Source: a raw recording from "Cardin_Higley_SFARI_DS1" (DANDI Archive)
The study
MeCP2 regulates gene expression; its loss causes Rett syndrome and its excess causes MECP2 duplication syndrome. The authors used widefield calcium imaging in awake, head-fixed mice to compare large-scale neocortical activity in control, MeCP2 knock-down and MeCP2 overexpression animals.

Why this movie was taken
It is one of many recordings, here from a female control of the CRISPR MeCP2 study (mouse 424). The dorsal neocortex, both hemispheres, is seen from above. GCaMP (470 nm excitation) brightens with pooled neural activity; each pixel pools many cells. The authors corrected for blood flow, but changes along the midline and rear veins are likely residual blood signal, and mottling is noise. Left: fluorescence, fixed contrast. Right: smoothed dF/F against each pixel's clip mean, black -3.2% to white +4.8%; mid-grey is near the mean. Clip: 0 to 59.7 s, 200 frames, 0.3 s apart, each averaging three raw frames taken at 10 Hz. Every 4th image line was used and enlarged by interpolation; motion and bleaching were not corrected. No scale; the view may be rotated or mirrored. No stimulus is listed. Wheel running (2 s means up to 10 cm/s) was recorded at about 8-12, 22-28 and 34-40 s, with more face movement around those times; otherwise wheel speed was near zero.

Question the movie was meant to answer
How does cortical fluorescence vary over space and time in this awake control mouse, and does it relate to running or face movement?

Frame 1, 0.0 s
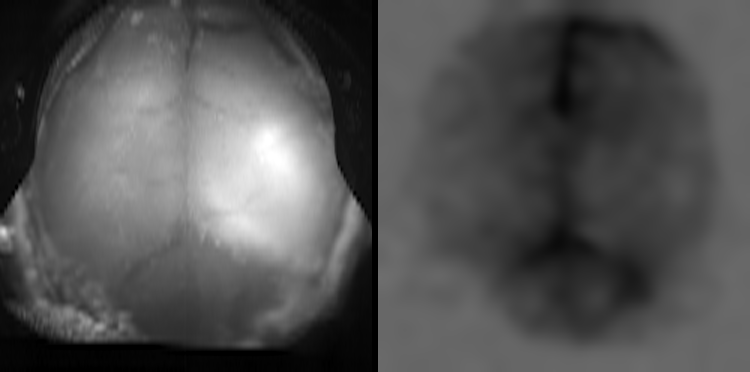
The dorsal neocortex of an awake mouse lies exposed to view, its two hemispheres meeting at the midline, with motor and frontal areas toward the front, somatosensory areas farther back and to the side, and visual and retrosplenial areas near the rear. Excitatory and inhibitory neurons there are linked by local circuits, thalamic input and callosal axons, so activity often rises in both hemispheres together. Spikes and synaptic input let calcium in, GCaMP binds it and brightens, and each pixel pools many cell bodies and much neuropil. In other mice, locomotion and facial movement accompany noradrenergic and cholinergic arousal across the dorsal cortex [PMC10238096]; this recording tests for a matching link in a control with normal MeCP2.

At the start the mouse is not running, and the cortex sits about 1.3% below its clip average in both hemispheres, with no distinct active area. This fits a quiet state. Bleaching cannot explain it, because bleaching would make the start brighter. The deepest decreases, to about -2.7%, follow the midline, the rear venous branches and a line along the front edge. In mice the superior sagittal sinus opens into the transverse sinuses at the rear and the rostral rhinal veins at the front [PMC10944460], so these decreases probably reflect blood rather than silenced neurons. The brighter raw fluorescence in one hemisphere has no dF/F counterpart, so it probably reflects uneven GCaMP expression, illumination or optical clarity.

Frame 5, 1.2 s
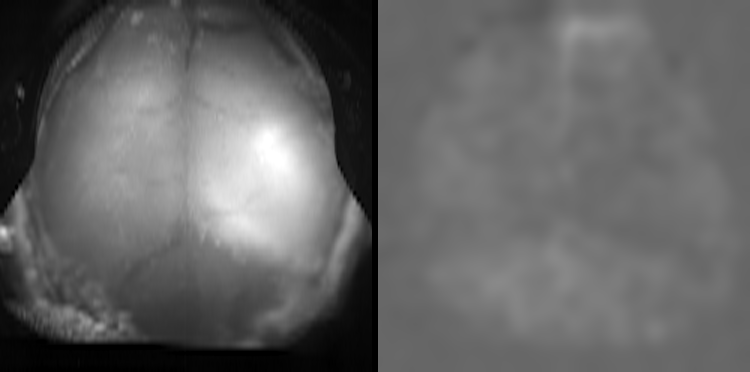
Both hemispheres recover together from the low starting state while the mouse is still not running. Cortical dF/F climbs over about a second, by roughly 1.6% on average, from below the clip average to slightly above it, with no focal source or travelling front. The mid-lateral cortex of the hemisphere with brighter raw fluorescence lags slightly at 0.9 s, a difference too small to interpret.

A shared rise in synaptic and spiking activity could produce this, as spontaneous arousal fluctuations do in other awake mice without running. But the midline and rear venous pattern also fades by 0.9 s, and the tissue behind the rear veins, which is not neocortex, brightens by about 2%, at least as much as the cortex. Vessels and non-neocortical tissue changing in step suggest that residual blood signal contributes. Sideways movement of the brain does not: vessels and tissue texture stay in place so closely that it could add only about 0.1 to 0.2%.

The recovery is also too fast for slow drift.

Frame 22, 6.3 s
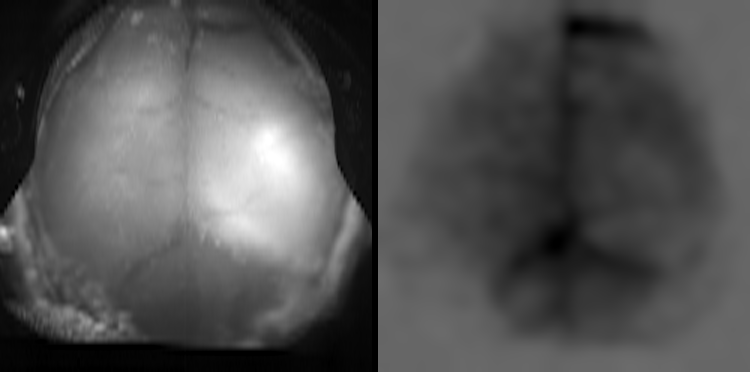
The cortex passes through a brief, widespread activation and then a deep decline, all before the first running bout. Between 3.0 and 3.6 s GCaMP fluorescence rises in both hemispheres, most strongly (about +3%) in the posterior-lateral cortex, probably including visual areas, of the hemisphere with brighter raw fluorescence, and to about +1 to +2% in the other. This regional peak makes a neural contribution more convincing than in the earlier rise. The mouse was not wholly still: the two-second record covering this peak has a trace of wheel movement and more face movement than its neighbours, so a small movement or arousal event may have driven it. The asymmetry could be real, or stronger GCaMP expression there could enlarge the response.

The rise has largely faded by 4.5 s. The rear venous junction darkens first, already at 5.1 s while the surrounding cortex is still near +0.7%, and the midline follows by about 6 s. By 6.3 s both hemispheres lie about 1 to 2% below average, with the veins lower still, near -2 to -3%. Active cortex typically draws extra blood after a second or two, so this vein-led trough may be incompletely corrected blood absorption added to reduced activity. The similar opening pattern may have been the tail of an earlier such event.

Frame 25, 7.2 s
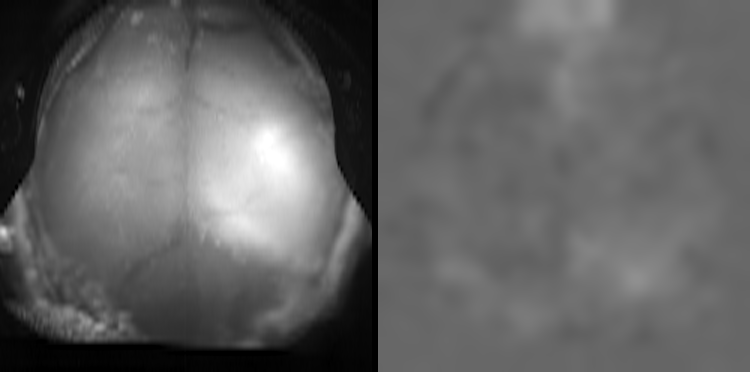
Both hemispheres climb out of the trough and return to about the clip average by 7.2 s, roughly a second before the first recorded running. The recovery is not uniform in time: at 6.6 s the lateral cortex is still low, even slightly lower in the hemisphere with brighter raw fluorescence, while the rear veins have begun to lighten. The whole cortex then rises by about 1.5 to 2% within 0.6 s, again without a travelling front.

Renewed synaptic and spiking activity probably contributes, and in other mice arousal-related cortical activity can rise before running begins, but a similar recovery at 0.9 to 1.2 s preceded no running, so the timing alone is weak evidence. Clearing blood absorption is the main alternative, because the midline and venous darkening disappears over the same period. The small increases at the front edge and near one rear venous branch lie where the signal had been darkest, so they are probably vascular rather than local neuronal activation.

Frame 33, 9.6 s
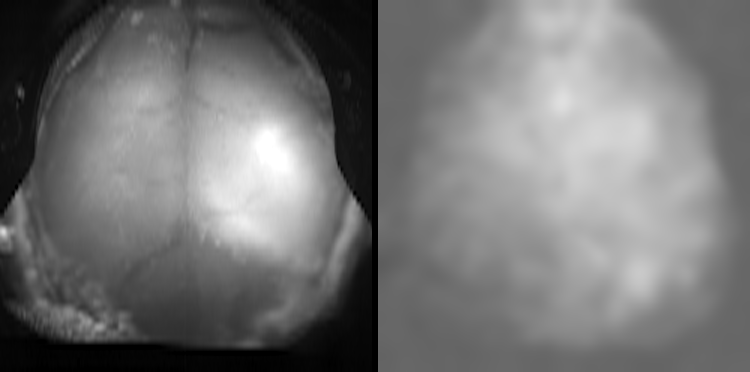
The cortex builds in two steps to a broad, two-hemisphere activation around the start of the first running bout. The first step is already present at 7.5 s, just before the first period with recorded running: cortex averages about +1%, most in central and posterior-lateral cortex of the hemisphere with brighter raw fluorescence (up to +1.7%), while the midline, front edge and one rear venous branch reach about +2%. It is only partly lost at 8.1 s, and most cortex then holds near +1% until 9.0 s. Tissue signal climbs to about +1.8% at 9.3 s, then by 9.6 s to roughly +2.3 to +3.3% across frontal and central cortex, probably including motor and somatosensory areas, and more weakly in lateral cortex of the dimmer hemisphere.

The final jump is probably largely neural, because it fills tissue away from the large vessels. The vein-shaped part is probably blood: in other mice, veins draining into the sagittal sinus and in the dura lose hemoglobin soon after locomotion starts [PMC11931294], which would reduce absorption and brighten them. Calcium-insensitive GFP can itself appear to brighten by about 1% at locomotion onset [PMC12119086], so the early +1% step is ambiguous. Running-related arousal and sensorimotor input could drive the larger step. Wheel speed is known only as two-second means, so whether the cortex or the wheel moved first cannot be settled.

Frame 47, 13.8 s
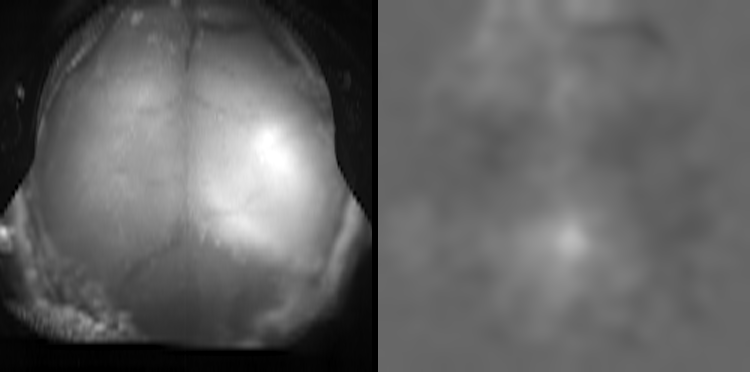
The cortex reaches its strongest activation so far midway through the running bout, then quiets abruptly. From 10.2 to 10.8 s it holds a plateau: dF/F exceeds the +4.8% display limit across medial cortex of both hemispheres, from frontal areas to probably retrosplenial cortex, at 10.2 and again at 10.8 s, while lateral areas reach about +2.5 to +3%. By 11.1 s most tissue has dropped to about +1.3 to +3%, and by 11.7 s lateral cortex is near +0.5% and central cortex near +1%. Running is recorded for the 10 to 12 s period as a whole, so the drop may fall during running or as it stops. A synchronous volley of firing driven by a transient arousal or movement signal is likely, with GCaMP releasing calcium as firing falls.

The rear venous junction stays near +4 to +4.7% until 13.2 s and the midline near +2.6%, long after lateral cortex has faded, and posterior-medial cortex next to them stays near +2%. This slower, vessel-shaped signal probably reflects reduced blood absorption, fitting the loss of blood that dural veins show during locomotion in other mice [PMC11931294], and it may also have inflated the medial peak. By 13.8 s it is weaker, and central and mid-lateral cortex are slightly below average, without the deep trough that followed the earlier activation.

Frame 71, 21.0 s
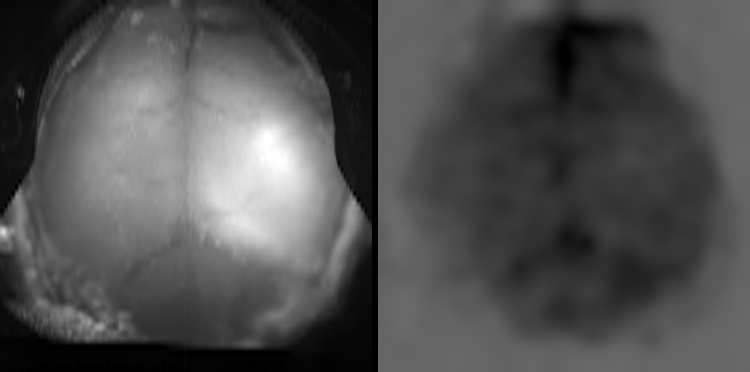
With the wheel nearly still, the cortex swings up and down several times, ending in its deepest sampled trough since the first running bout. It rises to about +1.3% at 15.9 s, with frontal cortex near +1.8% on both sides. Within this rise, from 15.3 to 15.9 s, a small patch of lateral cortex in the hemisphere with brighter raw fluorescence reaches about +1.8%, roughly twice the matching spot opposite. It lies away from the large veins, so it is probably a local volley, perhaps somatosensory. The cortex falls to -1.1% at 17.1 s, recovers to about +1.2% by 18.3 s, and drops to about -1.5% by 21.0 s. Broad fluctuations therefore do not require running.

Blood and neural signals seem to mix in different proportions. The rear venous junction exceeds the cortex in the rises, reaching about +4.5% at 15.6 s and +4.3% at 18.0 s, which points to changing blood absorption. At 17.1 s, however, the cortex darkens across both hemispheres while the junction is among the least dark structures, near -0.1%, so reduced firing is a stronger candidate for that dip. At 21.0 s the front edge, midline and junction are darkest again and the tissue behind the rear veins darkens too, fitting blood volume with a possible drop in activity.

This last trough comes about a second before the next bout, but the 17.1 s dip led to no running, so it is a poor predictor.

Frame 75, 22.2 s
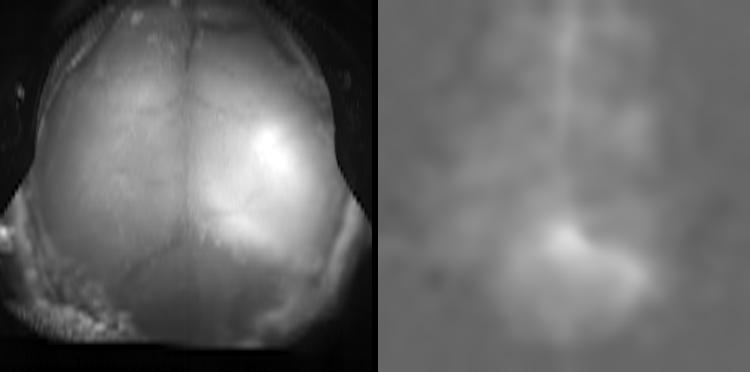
The cortex falls a little further, then rebounds as the second running bout begins. Both hemispheres reach about -2% at 21.3 s, so the trough was not yet complete at 21.0 s. Recovery is under way by 21.6 s, brings most tissue near average by 21.9 s, and leaves much medial and central cortex about 1% or more above average at 22.2 s.

During the final dip frontal and lateral tissue darkens while the rear venous junction lightens slightly, so vessel signal alone does not explain it; reduced neural activity may contribute. The rebound probably includes renewed synaptic and spiking activity, perhaps from arousal as running starts at about 22 s. However, its largest increase, over 3%, is at the rear venous junction, with +2.5% along one branch and the tissue behind also brightening. Residual blood signal dominates there, and veins losing blood as movement starts, as in other mice [PMC11931294], would brighten in this way. Recovery begins just before recorded running, as in the first bout, but similar rebounds occurred without running.

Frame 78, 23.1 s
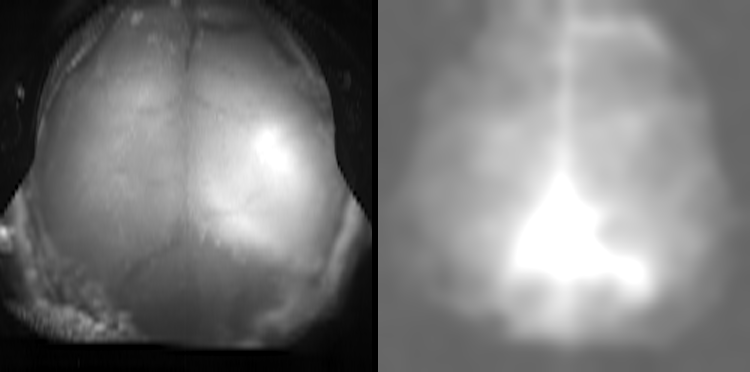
Within about a second of the second bout's first recorded running, both hemispheres enter a broad activation, with by far the largest increase at the back near the midline. Paired central areas of both hemispheres, probably sensorimotor, stand out first, at about +2% at 22.5 to 22.8 s, while frontal and lateral cortex is near +1%. By 23.1 s central cortex reaches about +3%, frontal cortex +2% and mid-lateral cortex +1.5 to +2%. The paired pattern, away from large vessels, suggests a shared rise in synaptic and spiking activity, probably driven by arousal or sensorimotor input. A strong rise in a second bout modestly strengthens the link to running, although the two-second wheel record does not allow the lags to be compared.

The posterior increase is harder to read. It follows the rear venous junction and branches until 22.8 s, when the junction is already near the +4.8% display limit, then exceeds that limit at 23.1 s in a patch spreading forward, probably into retrosplenial cortex. Retrosplenial neurons may contribute, since this jump is fast for blood volume alone. However, the midline and the tissue behind the veins brighten too, so residual blood signal probably inflates it. The bright front edge in one hemisphere follows a vessel-shaped line, probably a rostral rhinal vein, and is likewise probably vascular.

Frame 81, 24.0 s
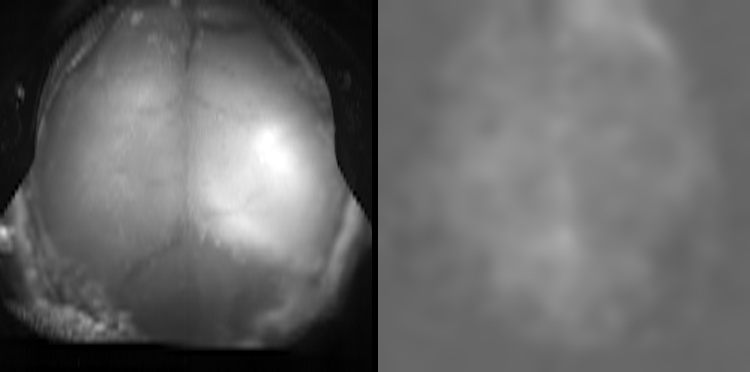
The cortex's second running-bout activation peaks and collapses within about 0.6 s, although running continues. At 23.4 s dF/F reaches roughly +3 to +3.6% in frontal and central cortex of both hemispheres, while the saturated posterior patch extends forward along the midline. By 23.7 s most cortex is near +2%, and by 24.0 s only about +1%. The collapse comes just before the period with the highest recorded wheel speed of the clip, so this activation is a transient early in running. That fits a brief arousal or movement-related volley better than firing that follows wheel speed.

Posterior-medial cortex loses nearly half its signal by 23.7 s, exposing the rear venous junction, both branches and the midline as the last bright structures, with the junction still above +4%. So the peak probably combined retrosplenial and other medial activity with a vascular component. Unlike in the first bout, the vessels fade almost with the cortex, and the junction is down to about +1.8% by 24.0 s. This speed argues against slow blood-volume change alone, so out-of-focus light from neighbouring active cortex, or rapid narrowing and refilling of the veins, may contribute. The brain's image shifts too little for sideways motion to matter.

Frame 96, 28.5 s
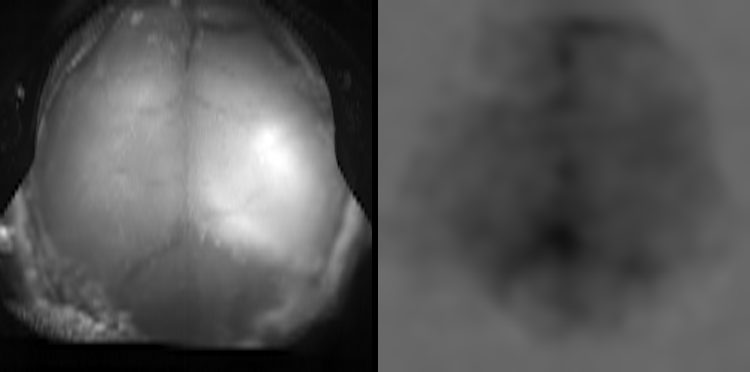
The cortex activates a second time within this running bout, then sinks into a trough as the wheel slows and running ends. By 24.6 s GCaMP signal is up again in central cortex of both hemispheres (about +1.4 to +1.7%) while the midline stays comparatively low, which favours neural activity over vessel signal; a flash of the rear venous junction to nearly +4% at 24.3 s, gone by the next frame, is probably vascular. At 25.5 s the signal reaches about +3% in posterior-medial and +2.2% in posterior-lateral cortex, probably retrosplenial and visual, mainly in the hemisphere with brighter raw fluorescence, although the venous junction and one branch are equally bright. Activity thus comes in separate volleys within this bout, this one during its fastest recorded wheel period, perhaps following fluctuations in arousal or movement.

The cortex holds this level until about 26.1 s, then drops to near average within 0.3 s, when the midline and rear venous junction have already darkened. It drifts to about -0.7% at 27.0 to 27.3 s, recovers to slightly above average at 27.9 s, then reaches about -1.1% at 28.5 s, with the venous junction near -2.4%. Darker vessels fit a delayed, incompletely corrected blood response, as after the activation near 3 s, probably combined with reduced firing. The sharp drop falls at about the time wheel speed fell from its highest value to nearly zero, so slowing could have triggered it.

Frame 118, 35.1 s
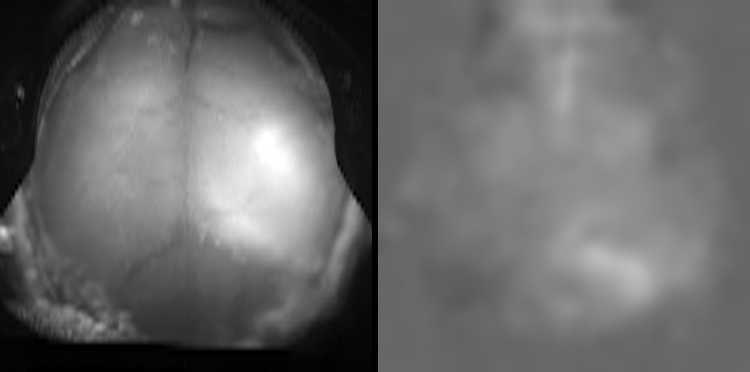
Between running bouts the cortex keeps swinging as a whole, and its large veins reach their darkest level so far before it recovers into the third bout. Most tissue returns to about average at 29.4 to 29.7 s, while the rear veins stay dark. By 30.6 s central and posterior cortex of both hemispheres is near -1.5 to -2%, although anterior-lateral cortex is relatively spared, and the rear venous junction falls below the -3.2% display limit until about 31.5 s. Averaged over the cortex this trough (about -1.5%) is shallower than the one at 21.3 s (about -1.9%), yet the veins are darker. The tissue behind the veins darkens too, so increased blood absorption probably dominates, perhaps added to reduced firing. No strong activation is sampled just before this trough, so it need not be a delayed response to one.

The cortex is near average by 33.0 s and dips to about -0.9% at 33.9 to 34.2 s, around running onset. By 35.1 s central cortex of both hemispheres reaches about +1.2 to +1.5%, probably through renewed synaptic and spiking activity. This third rise near a running onset modestly supports a link to running. The strongest increase, about +2.6%, follows one rear venous branch at the cortical edge, where blood signal is likelier than local visual activation.

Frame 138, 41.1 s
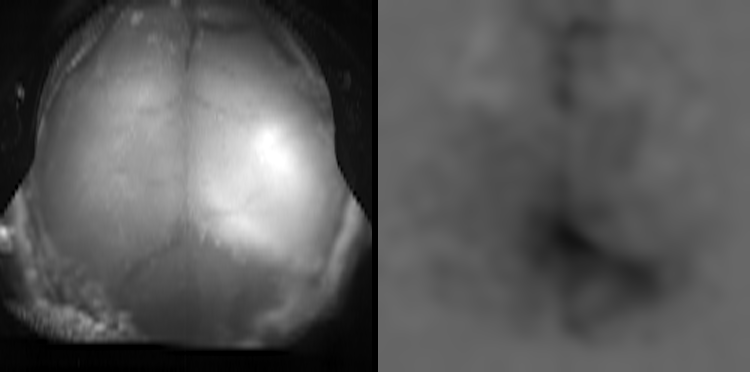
Both hemispheres build to a broad activation in the third running bout, then fall quiet as the wheel slows. By 36.0 s frontal and central cortex is near +2%, with the rear venous junction and branches brightest. Paired central areas of both hemispheres, probably sensorimotor, stand out from 35.7 s and peak at about +3% at 36.6 s, which favours shared synaptic and spiking activity. Cortex then drops by half between 37.2 and 37.5 s and is near average by 38.1 s, in the period when recorded wheel speed fell from 6 to 2 cm/s.

The rear signal moves between vessels. The branch beside the hemisphere with brighter raw fluorescence peaks at about +4.4% at 36.3 s and fades, while the junction passes the display limit from 36.6 to 37.2 s and the branch of the dimmer side reaches +4.6% at 36.9 s. This suggests the two transverse sinuses changing blood content at slightly different times, with some retrosplenial activity possible next to them. The front edge also brightens, to over +3% at 37.2 s, and again by about 1% at 40.2 s when cortex is low; it follows a vessel-shaped line, so it too is probably venous.

From 39.6 s the cortex slips to about -0.6% by 40.2 s and has partly recovered by 41.1 s, while the rear veins darken further, to about -2.4%. A delayed blood response, perhaps with reduced firing, fits this.

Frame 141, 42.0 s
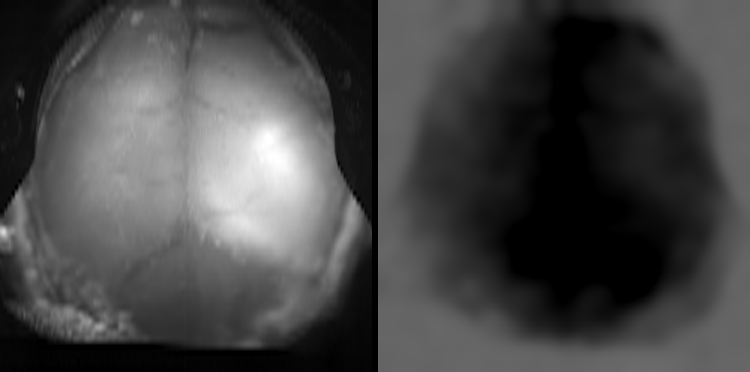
The cortex plunges into by far its deepest trough so far, about two seconds after the third running bout ends. At 41.4 s both hemispheres are still near average, with only the rear venous junction and branches clearly dark; the junction has been low for almost two seconds. By 41.7 s these veins reach the -3.2% display limit and most cortex is near -1.5%. By 42.0 s medial cortex of both hemispheres, from frontal to probably retrosplenial areas, reaches or passes the limit too, while lateral cortex lies around -2 to -2.5%.

Because the fall starts near average, it is not simply GCaMP releasing calcium after a volley. The vein-led, midline-centred pattern, which includes tissue behind the veins, points to blood absorption, perhaps as the large veins refill after movement. The brain's image shifts too little for sideways motion to cause a change of this size. The fall of about 2.4% within 0.6 s across all cortical areas is fast for blood volume, so a synchronous drop in firing probably adds to it, but cannot be separated here. A deep trough also followed the second bout but not the first, so the link to stopping remains tentative.

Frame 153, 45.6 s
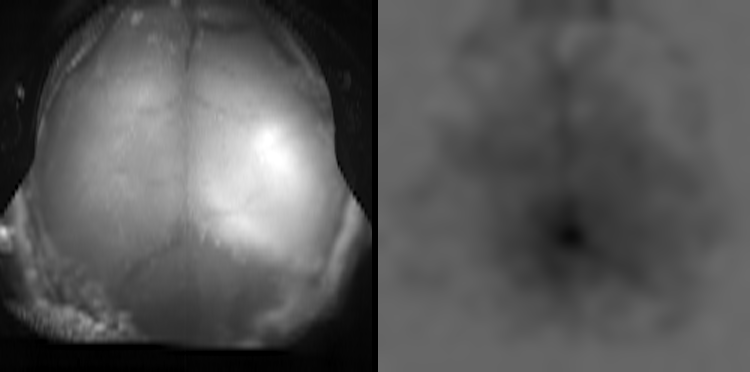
The cortex climbs out of its deepest trough in steps, without running, but stays below average throughout. The broad medial darkening shrinks to the thin midline and rear venous junction within 0.6 s, and by 43.2 s most tissue is near -0.9%. A synchronous pause in firing ending could explain the fast part, while the vessel-shaped remainder fits lingering blood absorption. Movement of the brain is a poor explanation, because vessels and tissue texture keep their places.

Both hemispheres then sink again to about -1.7% at 43.8 to 44.4 s, with the junction below the display limit and one branch near it. Frontal areas are relatively spared on both sides, near -1.1%, while posterior-medial cortex reaches -2.7%, so the dip is not uniform; anterior-lateral cortex was spared in a similar way at 30.6 s. Central and posterior neurons may be quieter, or blood signal may be stronger there. By 45.6 s most cortex is back near -0.7%, and the junction is the main dark structure left. With the mouse no longer running, this second swing again shows that large fluctuations do not need locomotion, and the unbroken low level suggests a quieter, less aroused state, more venous blood, or both.

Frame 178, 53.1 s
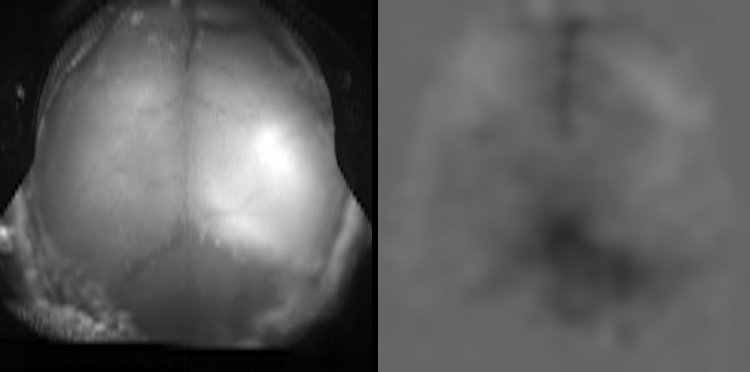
The cortex falls into another deep trough while the mouse is not running, then recovers through a smaller dip, and by the end the front and rear have separated. At 46.8 s medial and posterior tissue darkens first, with the rear venous junction below the display limit and anterior-lateral cortex relatively spared. The trough is deepest at 47.4 s, when cortex averages about -2.3% and the midline, junction, branches and posterior-medial cortex are at or near the limit; by 48.0 s cortex is already back to about -1.6%. The junction falls about half a second before frontal and lateral cortex, which again favours blood absorption, with a shared drop in firing probably adding to it. The trough comes about seven seconds after running ended, which weakens the link between stopping and deep troughs.

Tissue returns to about average by 49.2 s, dips to about -1% at 49.8 to 50.1 s with the rear junction near -2.6%, and climbs to about +0.8% at 52.5 s, most in lateral cortex of both hemispheres. At 53.1 s anterior-lateral cortex stays slightly positive on both sides, while the venous junction, one branch and the tissue behind them drop to about -0.7 to -1.7%. Vascular signal at the rear can therefore change largely apart from the paired anterior-lateral signal, which may be neural.

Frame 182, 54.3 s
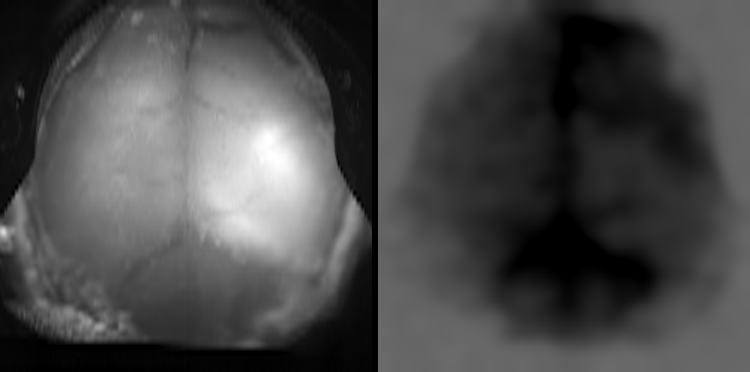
Both hemispheres drop into another deep trough, about 14 seconds after the last running bout. The midline and rear venous junction lead, darkening to about -1.5 and -2.5% by 53.4 s while anterior-lateral cortex is still near average. Most cortex then falls quickly, to roughly -1.5% at 54.0 s and -2.1% at 54.3 s, as these vessels and both rear branches reach the display limit and the tissue behind them darkens too. The slower venous lead fits rising blood absorption, whereas the abrupt final fall suits a synchronous drop in firing better, perhaps added together.

This trough does not spare the front as earlier ones did. Frontal and anterior-lateral cortex of the hemisphere with brighter raw fluorescence falls furthest away from the midline, to about -2.5%, while its central cortex stays nearer -2%. Anterior-lateral cortex on that side was slightly positive at 53.1 s, so its signal swings more than its neighbours' over this second. Displacement of the brain across the fluorescence gradient there is far too small to produce either sign. Local activity rising and then falling, or local blood in front of the visible veins, remains possible. Another trough without running further weakens the link to stopping.

